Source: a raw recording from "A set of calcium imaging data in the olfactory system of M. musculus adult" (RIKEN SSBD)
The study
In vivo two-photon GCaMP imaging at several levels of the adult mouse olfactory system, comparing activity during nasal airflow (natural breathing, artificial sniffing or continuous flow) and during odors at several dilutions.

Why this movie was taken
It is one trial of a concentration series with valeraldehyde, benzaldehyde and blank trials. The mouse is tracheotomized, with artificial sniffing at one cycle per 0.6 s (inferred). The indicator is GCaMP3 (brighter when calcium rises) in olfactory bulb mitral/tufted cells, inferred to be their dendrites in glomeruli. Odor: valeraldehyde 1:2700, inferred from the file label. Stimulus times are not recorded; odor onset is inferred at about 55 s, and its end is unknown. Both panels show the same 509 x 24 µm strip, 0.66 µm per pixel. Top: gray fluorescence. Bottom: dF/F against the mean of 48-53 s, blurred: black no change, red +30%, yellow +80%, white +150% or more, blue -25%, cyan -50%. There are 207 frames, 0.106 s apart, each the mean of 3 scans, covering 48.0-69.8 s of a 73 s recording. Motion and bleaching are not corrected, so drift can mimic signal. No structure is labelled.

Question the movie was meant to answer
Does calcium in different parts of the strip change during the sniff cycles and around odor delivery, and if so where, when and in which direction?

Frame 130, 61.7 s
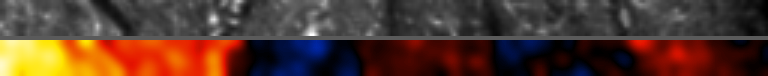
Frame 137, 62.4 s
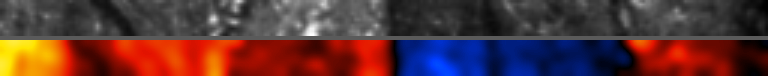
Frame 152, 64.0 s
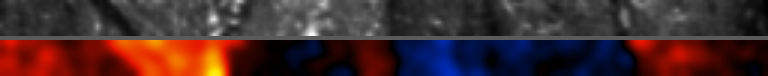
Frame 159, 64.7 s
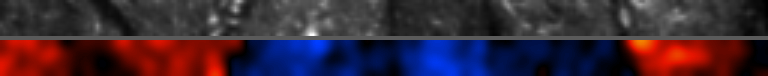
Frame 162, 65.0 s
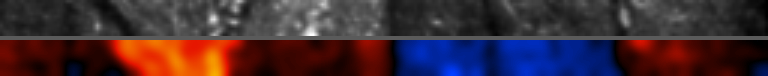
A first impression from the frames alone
Excited glomerulus flips within about one sniff to long-lasting suppression that also shrinks its airflow rhythm. Seen: middle dendrites carry about 30-70% of sniff-modulated odor signal until about 61 s, cross their pre-odor mean near 61.8 s, are 15-17% low by 62.2-62.4 s and stay 9-18% low to 69.8 s, with less than half the pre-odor sniff swing (measured in the notes). The gray panel dims in the same place. Inference: a pure optical loss (overlying vessel dilation, bleaching, fixed attenuation) would scale mean and swing by about the same small factor, so a roughly 15% lower mean with a swing cut by more than half points to lost synaptic drive. The suppression appears only when delivery probably ends, while neighbours still carry odor signal. Elsewhere, suppressed mitral/tufted calcium usually accompanied reduced glutamate input (PMC8059884, cited in the notes), but a post-odor reversal in an excited glomerulus that also loses its airflow response could be a distinct after-effect: odor adaptation of the same sensory neurons that carry the mechanical signal, or slow presynaptic inhibition. A focus change that swaps in less responsive neuropil remains possible.

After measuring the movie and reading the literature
Odor-excited glomerulus falls quiet after odor ends
In one mouse, a single odor-processing unit of the olfactory bulb was strongly excited by valeraldehyde and, in 2 of 3 trials, then dropped below its starting calcium level for at least 8 seconds and kept only about a third of its usual swing with each puff of air; why is untested.

Artificial sniffs of clean air already drive rhythmic calcium signals in several glomeruli of this strip. The middle one swings by about 13% per sniff (colour scale). Valeraldehyde 1:2700 raises it by about 50% with a larger swing. As the odor probably ends, near 61.3 s, excitation collapses. Every frame after 62.3 s lies below the lowest pre-odor trough, and the swing stays at 37% of its earlier value. The residual rhythm is well above noise and recovers little by 69.8 s. The first reader's observation holds.

It repeats in 2 of 3 valeraldehyde trials, at 1:2700 and 1:900, with nearly the same timing and size. At 1:100 excitation lingers and no drop appears. Weak excitation by benzaldehyde and the blank give none. Motion, ROI choice, unknown black level and frame averaging do not produce the lost swing. A local focus change cannot be fully excluded, because there is no z-reference.

Lost excitatory drive is well supported, because 14% dimming would leave most of the rhythm. Its cause is untested. Two facts favour an after-effect of the glomerulus's own activity: strong excitation preceded both drops, and the drops match although the neighbours were far more active at 1:900. Several measurements speak against simple sensory adaptation. The glomerulus barely adapts while odor is present. Its most strongly excited trial kept the rhythm. Among 12 strongly excited territory-trials, 2 show the effect; among 6 that returned towards baseline, also 2. The central glomerulus at 1:2700 came back with its rhythm intact. I therefore give depressed sensory input about 30%, slow inhibition within the glomerulus 27% and lateral inhibition 22%.

The joint loss of mean and rhythm is not special to this glomerulus. It accompanies suppression elsewhere in these movies, also without sustained excitation, and the correlation holds without the two positives. In one case, far with benzaldehyde, the rhythm shrank without a low mean. What remains distinctive is the sequence: sustained excitation, then long quiet.

The nearest paper opened reports weaker glomerular responses after prolonged odor, of peripheral origin. It does not, in the passages read, report a lower resting level or smaller airflow rhythm. The source paper could not be read and may plot this trace. One mouse, one glomerulus and two positive trials make this a lead. Imaging sensory terminals during clean-air sniffs after odor, with repeated doses, varied duration and GABA-B block, would decide.

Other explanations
All untested by intervention. (1) Slow inhibition within the glomerulus (presynaptic GABA-B/dopamine, or feedforward) outlasting the odor, about 27%: fits lack of adaptation during odor no better, but can be unmasked when odor drive stops; PMC8059884 argues against purely postsynaptic inhibition. (2) Lateral inhibition from other glomeruli, about 22%: territories with no net late excitation also lose mean and rhythm (blank central, Val100 central and far, Bz900 right), so suppression without sustained prior excitation exists here. Against: neighbours differ strongly between the two positive trials. Glomeruli outside the 24 um strip are unseen. (3) Receptor chemistry: residual low-dose odor acting as inhibitor, or removal of tonic odor, about 12%; 1:100, where excitation lingers, cannot exclude it. (4) Focus change, bleaching or vessel shading, about 4%: no z-reference; against it, the same timing in two trials and an unchanged neighbouring rhythm. (5) Valve or airflow change, about 3%: blank middle keeps 88-90% of its swing, but the blank is not inert (central falls, then rebounds near 61.3 s). The remainder is a mixture.

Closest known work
Nearest: PMC4585128 (opened, passages). GCaMP2 glomerular responses fall to about 70% one minute after 30 s of odor, recover by 6 min, attributed to peripheral adaptation. Same: after-effect of odor in excited glomeruli. Left as new: resting level and airflow rhythm both reduced directly after about 6 s of odor, in one glomerulus; the passages read do not measure these.
PMC8059884 (opened, passages): mitral/tufted suppression usually accompanies glutamate below baseline; passages read concern suppression during odor. PMC3578271 (opened): odor-inhibited juxtaglomerular cells resume quickly or rebound at odor end, a different time course. PMC6397952 (opened): some mitral/tufted cells code concentration decrements, single-sniff scale. PMC3027679 (opened): nasal airflow drives mitral/tufted rhythm in rat. PMC7378796 (opened): sniff-locking; no after-odor passage found. PMC7335155 (opened), PMC4219419 (opened), PMC8369031 (opened), PMC8275716 (opened, no match): nothing matching in passages read.

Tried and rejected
Motion, duplicated or saturated frames, ROI choice and black level and simple optical scaling do not explain the lost swing. Raw-data processing: averaging 3 scans leaves about 5.7 frames per sniff and damps the swing equally before and after, and the sniff rate is unchanged for the neighbours; spatial smoothing and the strip projection could mix neighbours only near borders, while all thirds agree; excerpting hides 69.8-73 s, so full recovery time is unknown. A strip one plane deep cannot exclude a local z change.
Rejected as special: low mean with small rhythm is general here (r=0.84, 20 territory-windows; r=0.80, 18 without the two positives; not independent).
Rejected as general: an after-effect in every strongly excited glomerulus (2 of 12; 2 of 6 that returned).
The far territory also ends low with reduced swing in three valeraldehyde trials (ratios 0.71, 0.61, 0.51), but it had already fallen below baseline during odor, so it is a different sequence. Far in Bz900 ends near baseline with ratio 0.63-0.68, so rhythm can also shrink without a low mean. Phase was not interpreted.

